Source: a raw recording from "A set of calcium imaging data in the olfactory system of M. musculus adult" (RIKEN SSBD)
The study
The authors use in vivo two-photon GCaMP imaging in adult mice to record sensory neurons, their axon terminals in olfactory bulb glomeruli, and mitral/tufted cells, comparing activity during nasal airflow and during odors.

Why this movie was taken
It is one trial (field anterior2, trial 2, airflow rate 100, probably mL/min) of a series that repeats several airflow rates (50, 100, 200 and 300 are listed) in the same field. It was not chosen for what it shows and may be uneventful. GCaMP (variant not recorded) reports calcium in mitral/tufted cell dendrites in glomeruli. Both panels show the same 509 x 509 µm field, 1.99 µm per pixel. Left: fluorescence in gray, fixed contrast. Right: dF/F against the mean of 0-9 s; black no change, red +30%, yellow +80%, white +150% or more, blue -25%, cyan -50%. 104 frames, 0.429 s apart, 3-frame running mean, 0.0 to 44.2 s of a 45 s recording. Airflow times are not recorded; onset at about 13 s is inferred from other sampled trials, and the end is unknown. No motion or bleaching correction; sniffs are not resolved, and fast flicker or banding may be aliasing.

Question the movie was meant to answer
Does calcium in mitral/tufted dendrites change during nasal airflow at this rate, and if so where, when and in which direction?

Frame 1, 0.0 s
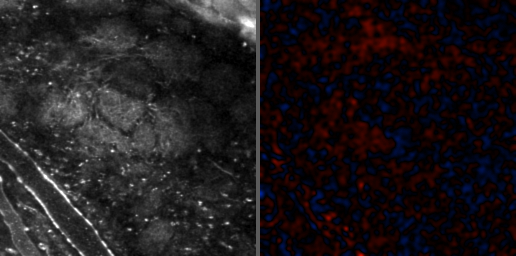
The dorsal olfactory bulb lies under the window, and its glomeruli are the rounded patches of neuropil where sensory axons synapse onto the apical tufts of mitral and tufted cells. GCaMP in these postsynaptic tufts fills several glomeruli near the centre of the field, with fine dendrites running between them. Dimmer neighbours may hold less indicator, lie deeper or be less active. Large vessels cross one corner; their bright walls and the scattered puncta are probably not glomerular dendrite.

In other work, each glomerulus collects axons from sensory neurons sharing one odorant receptor, and many of those neurons also respond to the pressure of airflow. Their glutamate depolarises the tufts and calcium enters, while periglomerular and short-axon cells can suppress the same or neighbouring tufts. Airflow alone could therefore raise calcium in some glomeruli and lower it in others.

Airflow has probably not begun, so this is resting activity. Calcium sits slightly above the baseline mean in an upper group of glomeruli and in the central cluster, while a small patch beside that cluster is slightly below. These weak differences follow tissue patches more than the pixel-scale speckle does, which suggests ongoing, perhaps breathing-driven, input, though early bleaching or slight tissue motion could contribute.

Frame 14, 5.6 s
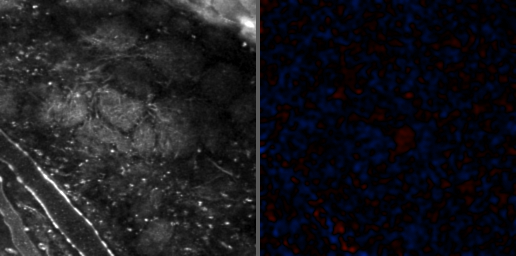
Before airflow has probably begun, the mitral/tufted tufts of one small glomerulus are fluctuating out of step with their neighbours. This rounded glomerulus at the edge of the central cluster was about 4% below baseline at the start and weakly above it by 0.9-1.3 s. At 3.4 s, lower-cluster and flanking tufts around it rose by about 3-4% while it stayed at baseline. By 4.7 s the relation had reversed: it was about 5% up, and still is at about 4%, while those neighbours sit 1-4% below. The signal fits its outline, so the "patch beside the cluster" in my first note is better read as this glomerulus.

Such local control is expected if its tufts share one receptor-specific input and local inhibition. Fluctuating sensory drive or release from periglomerular inhibition could explain the rise, but aliased sniff-coupled activity could too, and frame averaging makes the frames at 4.7 and 5.6 s partly overlap.

The upper group's initial excess had faded by 0.9 s. The field-wide shift to slightly below baseline is too diffuse to call inhibition; small movement or aliasing could contribute.

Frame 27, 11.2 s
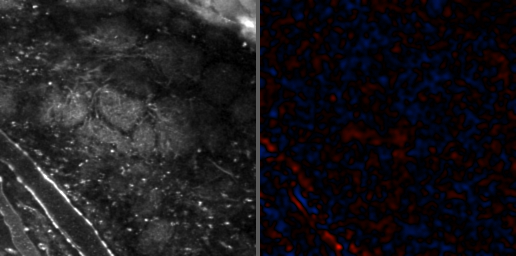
Resting activity in the mitral/tufted tufts keeps shifting from glomerulus to glomerulus, with no sustained response yet. The small glomerulus fell slightly below baseline by 6.4 s while its neighbour away from the cluster rose weakly. At 7.3 s it was still low as the lower central glomerulus and, more faintly, another cluster glomerulus rose. These rises had gone by 8.6 s. Now the lower central and small glomeruli are weakly up together, so their earlier opposition was not fixed.

Separate receptor-specific inputs, varying with breathing and shaped by periglomerular inhibition, could produce such patches. The brief opposite signs fit lateral inhibition but do not show it; sniff cycles aliased at different phases would look similar. All changes stay well under 30%, setting the background an airflow response must exceed.

Along the large vessel, paired gains and losses strengthen from about 9.4 s. This pattern suggests wall displacement, from slight tissue movement or a calibre change, rather than dendritic calcium.

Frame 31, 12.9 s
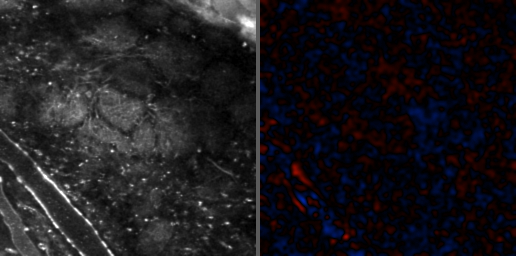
Mitral/tufted tufts still show weak, shifting activity, and no airflow response stands out as the inferred onset approaches. At 11.6 s, the rise spread from the lower central and small glomeruli into the large central glomerulus, then faded; only traces remain in the lower cluster. From 12.0 s, calcium dipped in the dim neuropil flanking the cluster, with a fairly sharp border against it. A dimmer glomerular area above the cluster was weakly up by 12.4 s. Both changes persist, although averaging makes these frames overlap.

That border suggests separate glomerular inputs more than uniform bleaching. The dip could reflect less sensory drive or periglomerular inhibition, but aliased breathing or tissue movement remains possible. Because it began before about 13 s, it is probably not caused by airflow, though that onset is uncertain.

Part of the vessel edge switched from gain to loss, strengthening the wall-displacement reading.

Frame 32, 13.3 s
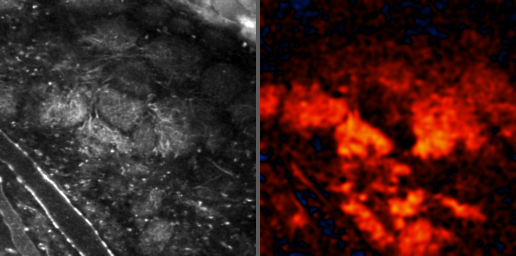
Many mitral/tufted tufts have abruptly and almost simultaneously taken up calcium, the first response clearly above resting fluctuations. Within one frame step, glomeruli on both sides of the cluster, the lower central glomerulus and several toward the vessel rose about 20-50%. Each frame averages three scans, so this probably understates the true step severalfold. The neuropil flanking the cluster beyond the small glomerulus, slightly down at 12.9 s, is now among the strongest responders, so that dip did not predict its response.

The timing matches the inferred airflow onset. Airflow probably drives the sensory axons, through pressure sensitivity or carried odorant, and their glutamate depolarises the tufts; a strong sniff could contribute.

The large central glomerulus and the small one beside it stay near baseline, at about 6% and 2%, between responding neighbours on the same scan lines. Their receptor-specific input may be less airflow-sensitive, or inhibition may cancel it. These sharp borders argue against tissue movement. The upper glomeruli rise only about 2-15%, but the rise grades smoothly with scan line across the field, so the scan had probably passed them before the drive arrived. No glomerulus is clearly suppressed yet.

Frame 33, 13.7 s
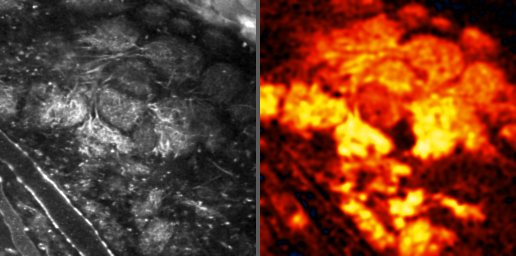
The response has spread to most glomeruli in view. The early responders have climbed to about 60-90%, with parts of the lower central and flanking tufts above 100%, and the upper glomeruli, barely up at 13.3 s, now reach about 45-55%. That rise fits their outlines and the fine dendrites running among them. Calcium in these fibres probably reflects mitral/tufted cell firing as well as local synaptic entry.

Airflow-driven glutamate release is still the likely cause. The upper group's lag need not be biological: the size of the first step followed scan-line order all across the field, as expected if one abrupt drive arrived partway through a scan, and frame averaging stretches every rise.

The large central glomerulus now rises about 30%, so it is a late, weaker responder rather than a silent one. It shares scan lines with early responders, so scanning does not easily explain its lag. The small glomerulus beside it stays low, at about 7%, from weak input or local inhibition. It is not suppressed, and its weak signal argues against general brightening.

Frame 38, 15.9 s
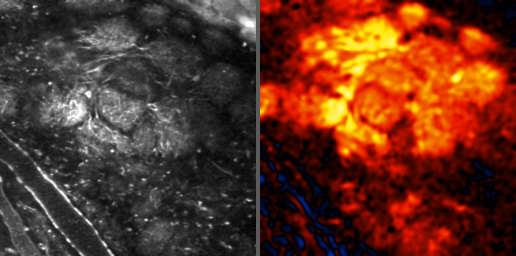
The mitral/tufted response has peaked and is now receding at different rates in different glomeruli. Tufts near the vessel and in the lower central glomerulus peaked around 14.2 s, some near or above 150%; the upper group peaked by 14.6 s. By 15.9 s, many early responders near the vessel are below about 40%, while the upper tufts and their connecting dendrites keep about 60-100%.

The large central glomerulus reached about 70%, and the small one beside it about 30% by 14.6 s, so the latter is a late, weak responder rather than unresponsive.

If airflow continues, receptor adaptation, presynaptic inhibition of sensory terminals and periglomerular inhibition could curtail the drive; a brief sniff or airflow ending are alternatives. One flanking patch fades on its outer side but stays near 100% beside the cluster, suggesting separate glomeruli. Two compact bodies, one at that patch's edge and one farther across, climb to about 100% after most tufts have peaked. They are probably juxtaglomerular cell bodies filling with calcium more slowly than the tufts; if GCaMP is confined to mitral/tufted cells, they would be external tufted cells. Vessel-edge losses are growing, but the tissue shifts by well under a micrometre, too little to explain the decline.

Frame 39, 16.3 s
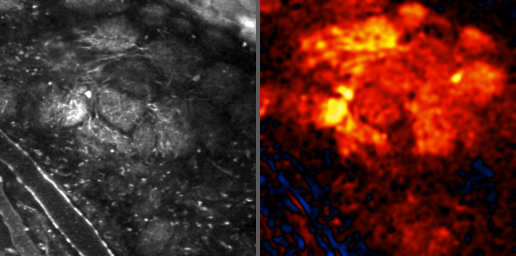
Calcium keeps falling in most mitral/tufted tufts, but one patch of neuropil barely changes, so the response is becoming more local. The large central glomerulus drops to about 27% and the lower central glomerulus to about 35%, while the upper group falls from about 80% to 60%. The patch flanking the cluster, on the vessel side, holds near 95% even as tissue directly beside it fades to about 20%.

Declining glutamate drive plus calcium extrusion and slow GCaMP decay could explain the general fall. The sharply bounded holdout suggests that one glomerulus or a subset of its tufts gets longer drive or weaker local inhibition. The compact body at its edge still rises slightly, to about 107%, while the one across the field has begun to fall, to about 90%. They may be juxtaglomerular cells with prolonged activity or slow calcium clearance.

Vessel-edge losses spread, and a small loss along a fine process outside the responding glomeruli looks more like displacement than inhibition. The shift is only a few tenths of a micrometre, so it affects sharp edges far more than glomerulus-wide signals. No glomerulus has clearly fallen below baseline.

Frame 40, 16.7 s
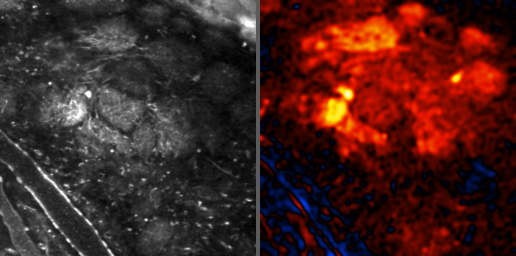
Mitral/tufted tufts are still losing calcium, and even the longest-lasting patch has now begun to fall. The large central glomerulus drops to about 20% and the small one beside it to about 9%, while the lower central glomerulus keeps about 24% and the upper tufts about 47%. The fine dendrites below the upper group fade faster than the tufts, from about 42% to 24%.

Where the signal falls quickly, calcium entry has probably dropped and extrusion now dominates. The flanking patch slips from about 96% to 83%, still far above its surroundings, which suggests longer drive or weaker local inhibition, although slow GCaMP unbinding after its high peak could prolong it. The compact body at its edge stays near 105%, whereas the one across the field dims from about 91% to 77%. If they are juxtaglomerular somata, their small surface relative to volume would slow calcium clearance, so persistence need not mean continued firing.

Losses along the vessel and near the outlying fine process persist and broaden slightly, fitting a small displacement that is too slight to account for the decline. No glomerulus is clearly suppressed.

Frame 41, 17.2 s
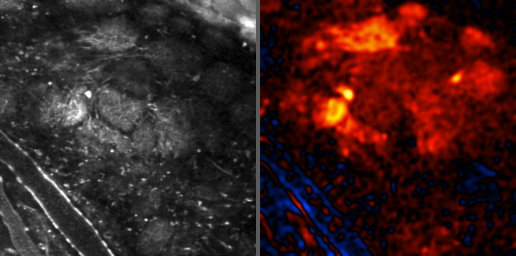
Mitral/tufted calcium is still draining from most tufts, but more slowly, as expected when entry has largely stopped and extrusion plus GCaMP unbinding set the pace. The large central glomerulus is down to about 13%, the small one beside it is essentially at baseline, and the dendrites below the upper group have faded to about 17%. The upper tufts barely change, holding near 45%, so their drive or clearance probably differs from that of the cluster.

The flanking patch keeps falling, now at the fastest rate in view, from about 83% to 68%, and no longer stands apart as a holdout. Its early drive has probably lapsed too, a few scans later than its neighbours'. Both compact bodies dim as well, the one at its edge from about 105% to 94% and the one across the field from about 77% to 62%. The latter peaked earlier, so these possible juxtaglomerular cells need not share an input.

Losses along the vessel strengthen again, so slight displacement continues. No glomerulus is clearly suppressed.

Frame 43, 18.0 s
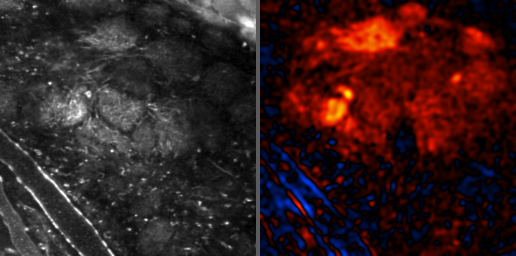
The small glomerulus beside the large central one has crossed from baseline to about 3% below it while its neighbours stay above. The loss began as scattered spots at 17.6 s and now fills much of its outline, making it the first glomerulus to dip clearly below baseline since the response began. Less sensory drive or periglomerular and short-axon cell inhibition could lower calcium in its tufts. However, the dip is still no larger than its resting excursions, and aliased breathing could contribute.

Elsewhere decay is uneven. The lower central glomerulus falls to about 13%, while the large central one has stopped declining, at about 11-15%, and the upper tufts lose little, at about 41%.

The flanking patch has also stopped falling, holding at about 55% since 17.6 s, so new calcium entry there now probably balances extrusion. Both compact bodies instead dim markedly, the one at the patch's edge to about 62% and the far one to about 40%. If they are juxtaglomerular cells, their calcium was prolonged but is now clearing.

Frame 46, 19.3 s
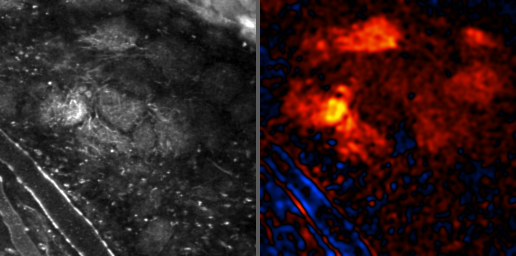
Calcium is entering some mitral/tufted tufts again, so the response now has a second, local phase. The flanking patch climbs from about 55% to 72% by 18.9 s and holds. Its outer surround and the lower central glomerulus also rise, more weakly, each to about 20%. Slow clearance cannot produce a rise, so these tufts are receiving new input. Renewed sensory drive, from continuing airflow or a breath, is likely; released inhibition could contribute.

The large central glomerulus instead falls to about 7%, and the small one stays about 4% below baseline with its outline filled more evenly. The upper tufts slip to about 36%, and a small glomerulus beside them fades almost to baseline. Opposite changes in neighbours fit separate inputs or lateral inhibition, and argue against focus alone, although vessel-edge losses persist.

The compact body beside the patch keeps dimming, to about 30%, and the far one fades into a glomerulus that stays near 17-19%. If they are juxtaglomerular cells, they do not share this renewed activity.

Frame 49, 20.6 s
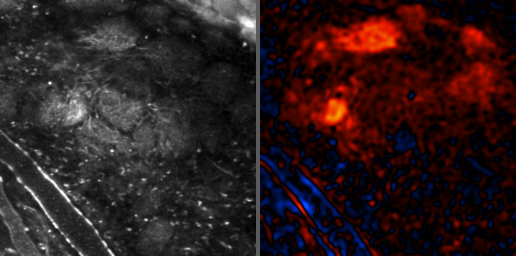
The second phase of mitral/tufted activity is already fading in the cluster, while the upper tufts hold a plateau. The flanking patch falls from about 73% to 49%, and its surround and the lower central glomerulus lose most of their renewed rise, each to about 10%. A pulse this brief fits a transient bout of sensory drive followed by calcium extrusion.

The upper tufts declined only gradually from about 45% at 17.2 s, dipped to 31% at 19.7 s and are back at 35%, longer than slow GCaMP unbinding alone would readily explain. Continuing entry probably balances extrusion there, which would fit ongoing airflow. A small glomerulus beside this group, which rose to about 90% in the first surge and had faded to near baseline by 19.3 s, brightens again to about 13% with them.

The small glomerulus by the large central one has stayed about 3-5% below baseline since 18.0 s, with a stable outline. This persistence favours reduced drive or sustained local inhibition over a passing fluctuation, though slight displacement could contribute.

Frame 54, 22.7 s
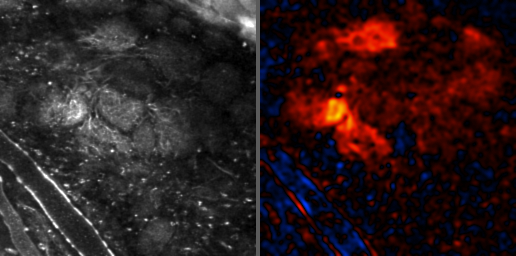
Calcium is entering tufts on the lower side of the cluster for a third time, while other glomeruli follow a different course. The lower central glomerulus climbs from about 9% to 19%, filling its outline up to a sharp border with the large central one, which stays near 10% or less. The flanking patch and its surround rise with it, the patch from about 44% at 21.0 s to 60% at 22.3 s. The pulse at 18.9 s was therefore not an isolated bout: these sites fluctuate together, about 3.4 s apart, probably on recurring, similarly timed sensory drive.

The glomeruli across the field and neuropil beyond the small glomerulus instead rise weakly, to about 20% and 12%, until about 21.5-21.9 s, then fade. Separate inputs or lateral inhibition could offset their timing, but so could breathing aliased at different phases.

The upper tufts run opposite to the patch, slipping from about 36% to 25% as it peaks and recovering slightly to 28%. The small glomerulus stays about 5% below baseline even as its neighbours rise, favouring local suppression or weak input over general signal loss.

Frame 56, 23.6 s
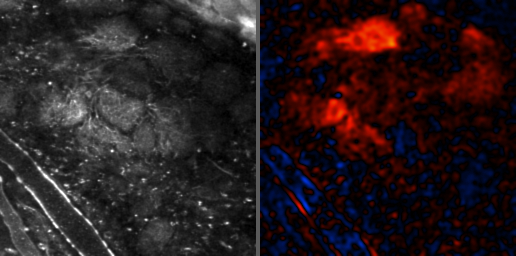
The third bout in the cluster's lower tufts is ending quickly, while the upper tufts have regained calcium, so the two groups have been moving in opposite directions. The flanking patch drops from about 59% to 29%, and its surround and the lower central glomerulus fall with it, to about 8% and 11%. Their joint fall supports similarly timed drive that has now lapsed. The patch clears calcium faster here than just after its first peak, so continued entry, rather than slow GCaMP unbinding alone, probably sustained that earlier signal.

The upper tufts recovered from about 28% to 35% at 23.2 s and still hold about 32%, strongest at one edge, so their slip was temporary. A small rounded glomerulus beside them, toward the field edge, rises to about 12% in step with them, as it did around 20.6 s. Separate inputs or lateral inhibition could explain the opposition, as could aliased breathing.

The small glomerulus stays about 6% below baseline as its neighbour's activity collapses, so its dip does not simply mirror that activity.

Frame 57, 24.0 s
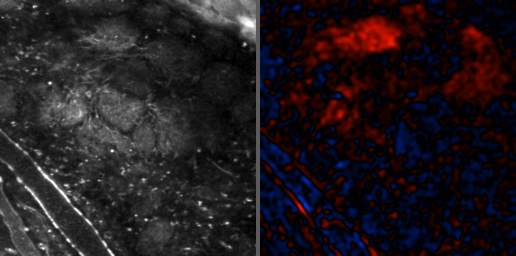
Calcium is now falling in both the cluster's lower tufts and the upper tufts, so their opposite movement was brief. The flanking patch drops from about 29% to 12%, its lowest level since the response began, and the lower central glomerulus is nearly back to baseline. The upper tufts fall from about 32% to 20%, below their earlier plateau, so their last rise was a short bout rather than a restored plateau. Sensory drive has probably lapsed in both groups, leaving extrusion to dominate; whether airflow has ended or this is only a trough between bouts cannot yet be told.

The glomeruli across the field decline less, from about 10-15% to 8-12%, with their outlines still evenly filled, which argues against uniform signal loss and fits separate input timing or slower clearance. Neuropil beyond the small glomerulus joins it slightly below baseline. That could be reduced drive or local inhibition, but the lower field also drifts diffusely down, so slight displacement may contribute.

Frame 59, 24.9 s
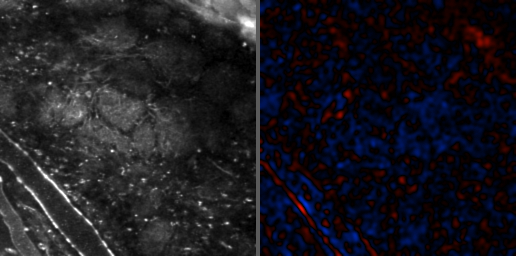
The mitral/tufted response has collapsed almost everywhere, suggesting that the drive shared by these glomeruli has ended. The upper tufts fall from about 20% to 6% by 24.5 s and to baseline now, much faster than at any time during their plateau. This supports continuing calcium entry, rather than slow GCaMP unbinding, as what held them up. The flanking patch loses its filled outline as well; its leftover specks of gain beside loss look more like displacement than active tufts. Across the field, only one small glomerulus at the edge keeps about 10-15%.

Airflow ending would explain such a widespread loss, although a pause between breaths could too, and only later frames can separate them.

The lower central glomerulus, the neuropil beyond the small one and other early strong responders now sit about 4-6% below baseline. Reduced input or lingering periglomerular inhibition could produce this undershoot, and slight displacement may add to it. The small glomerulus, at about -6%, no longer stands out from this dip, although its own loss began some 7 s earlier, while its neighbours were still active.

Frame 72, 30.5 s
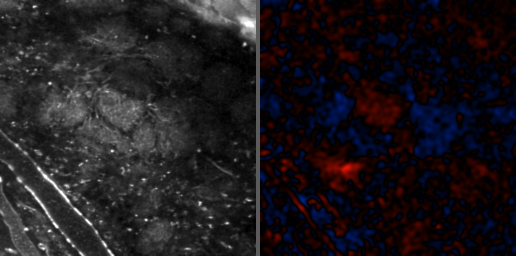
Mitral/tufted activity has returned to glomerulus-by-glomerulus fluctuation, without the shared surge seen earlier. Most former responders, including the upper tufts, stay at or a few percent below baseline for over 5 s, so the end of airflow now seems likelier than a pause between breaths.

The large central glomerulus, a late and weaker responder, begins gaining calcium around 25.7 s, fills its outline by 27.5 s, dips, and now holds about 7-8%. A patch between the cluster and vessel rises from about 27.5 s to roughly 11%, near 30% at its centre, clearly exceeding resting excursions. Glomeruli across the field join weakly from about 28.5 s. Such staggered rises fit separate sensory inputs; release from inhibition after airflow is possible but unproven.

The small glomerulus is back to baseline by 26.6 s, having been below it since about 18 s; that recovery rules out bleaching as the cause of its dip. Neuropil beyond it stays about 5% low with a clearer border, and the flanking patch also dips, to about -7%. Less input or local inhibition fits these bounded losses better than uniform bleaching. Vessel-edge changes weaken overall, so displacement is probably easing.

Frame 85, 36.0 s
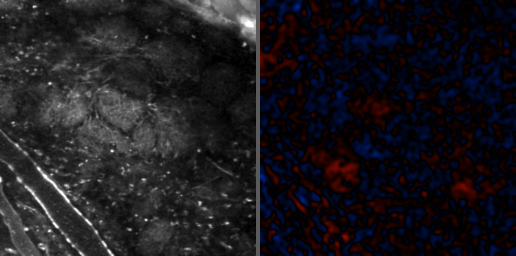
Mitral/tufted tufts remain in resting-like fluctuation, with no shared surge, and neighbouring glomeruli follow different time courses. The large central glomerulus gains calcium in separate bouts: its 7-8% rise is gone by 31.3 s, returns to fill its outline at 33.0-33.5 s, vanishes by 34.3 s, then comes back weaker and patchier at 35.2 s and is fading now. Recurring sensory drive, gated by local inhibition, could produce these bouts, but breathing aliased by the slow frame rate could mimic their timing.

The patch between the cluster and vessel eases at 31.3 s, rises again to about 12% at 32.6 s, over 20% at its centre, then declines to about 5-7%. It never returns to baseline, suggesting more prolonged entry, although nearby vessel-edge changes leave some displacement possible. A glomerulus across the field strengthens to just over 10% at its peak by 33.0-33.5 s, then shrinks to a small active spot.

The neuropil beyond the small glomerulus loses its bounded dip by about 33.5 s, so any reduced drive or inhibition there was temporary. The flanking patch's dip weakens from about -7% to -3%.

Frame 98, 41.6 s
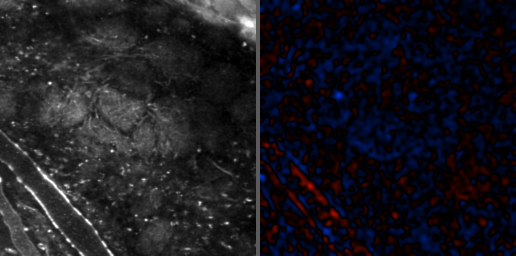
Mitral/tufted tufts go on fluctuating glomerulus by glomerulus, then quieten without another shared surge, so the 13.3-24.9 s response remains the only field-wide one. As the large central glomerulus falls to baseline at 36.5-36.9 s, the small one beside it briefly fills its outline, reaching about 8% at 37.3 s, then loses most of the rise by 37.8 s. Separate sensory inputs with local inhibition would allow this alternation, though aliased breathing could imitate it. The central one returns barely, by about 2%, around 39.9 s and fades again.

The patch between cluster and vessel stays about 5% up until 39.0 s, then nearly disappears, so its entry was prolonged but not steady. A glomerulus far below the cluster dips by about 3% within its outline at 36.9-37.8 s, and neuropil beyond the small glomerulus dips by about 5% at 38.6 and 40.8 s; reduced drive or inhibition could explain either, and both lie within the resting range.

By 41.6 s the cluster is diffusely low. Vessel-edge gains have strengthened again, so displacement has not steadily eased as I suggested at 30.5 s, and movement may contribute.

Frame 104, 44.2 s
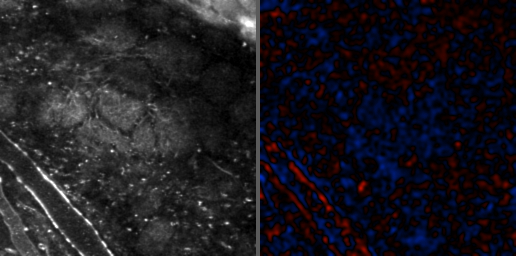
Mitral/tufted tufts end the trial near rest, with no new shared surge. The diffuse low signal over the central cluster thins at 42.5 s, gathers around the small glomerulus by 42.9-43.3 s, where it reaches about -6%, then spreads again through the cluster and the neuropil below it by 44.2 s. Because this loss crosses glomerular borders and stays weak, slight movement is at least as likely as reduced sensory drive or inhibition. Gains along the vessel edge persist, keeping displacement in play.

A weak rise, about 3%, across the dim glomerular area above the cluster at 44.2 s looks like another resting fluctuation. One compact spot below the cluster gains about 20% from 43.8 s. It flashed as briefly near 28 and 38 s, so it could be a juxtaglomerular cell, but a shifted punctum would look similar.

Across the trial, the clear effect is a rise in most glomeruli from about 13.3 s, which collapsed by 24.9 s. Airflow probably drove it, though without recorded timing that remains an inference. The best candidate for suppression is the small glomerulus: its dip was no deeper than at rest, about 3-6%, but lasted from about 18 to 26 s, longer than any resting excursion. Less input or local inhibition could explain it.

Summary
Each glomerulus pools axons from sensory neurons sharing one odorant receptor. In other work, airflow alone activates sensory axons in about half of glomeruli (PMC13116878); their glutamate depolarises mitral/tufted tufts, and local interneurons shape the resulting calcium entry. Until 12.9 s, tufts here showed only fluctuations of about 5% or less that shifted from glomerulus to glomerulus.

At 13.3 s calcium rose abruptly in many tufts, and by 13.7 s in most glomeruli and their connecting dendrites, peaking around 14.2-14.6 s, in places near or above 150%. The upper group's apparent lag follows scan-line order and is probably not biological. The large central glomerulus responded late and more weakly (about 70%), and the small one beside it least (about 30%).

Decay then differed by site. Many tufts fell within seconds, the upper group sank only slowly from about 45% to 30% after 17 s, and the flanking patch and lower central glomerulus rebounded around 18.9 and 22.5 s. Nearly all collapsed between 23.6 and 24.9 s, probably because shared sensory drive ended, and several then sat a few percent below baseline. Glomerulus-by-glomerulus fluctuations returned until 44.2 s, without another field-wide surge.

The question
Largely answered. Mitral/tufted calcium clearly changes, and the direction is up: most glomeruli rise at 13.3-13.7 s, and the frame at 13.7 s shows how widespread this is. The frames at 18.0 and 24.0 s show it narrowing to the upper group, the flanking patch and glomeruli across the field before it collapses by 24.9 s.

Neither onset nor offset was recorded, but three other trials at this rate start in the same frame or within one of it and collapse at the same time, so a chance sniff is unlikely and airflow lasting roughly 10 s is the likely cause. Pressure and carried odorant cannot be told apart. The small glomerulus's dip, seen at 18.0 s, is only about 5% but lasted about 8 s and recurs in those trials, so a local decrease is probable; inhibition as its cause is unproven. In one trial each, the upper tufts were back at baseline by about 18.4 s at rate 50 and held about 65% at rate 300, which suggests that the sustained phase depends on rate.

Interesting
1. The upper tufts kept a slowly sinking plateau for about seven seconds, then lost it within about one, while many early responders decayed soon after their peak. The flanking patch instead pulsed about every 3.4 s, out of step with them. Its rebounds come at similar times in other trials at this rate, which argues against free-running breaths. Different receptor inputs may adapt differently, or inhibition may differ. I am confident of the difference, not its cause. Imaging axon terminals and tufts together, with airflow and breathing recorded, would separate these.

2. The small glomerulus stayed low, about 7%, at 13.7 s between strong responders, then dipped below baseline while neighbours were still active. Its receptor may be nearly airflow-insensitive, or inhibition may cancel its input. The weak response and the dip are both repeatable; the mechanism is open. An odor that activates it and local GABA receptor block would test this.

3. A compact body beside the flanking patch, and another across the field, peaked one to two seconds after most tufts and were still bright at 18.0 s. The same bodies do this in other trials, so a chance focus shift is unlikely. They are probably juxtaglomerular somata with prolonged firing or slow calcium clearance; such responsive cells lie mostly within 20 µm of their glomerulus (PMC3578271). Confidence is moderate; a cell-type marker and targeted recording would decide the type.

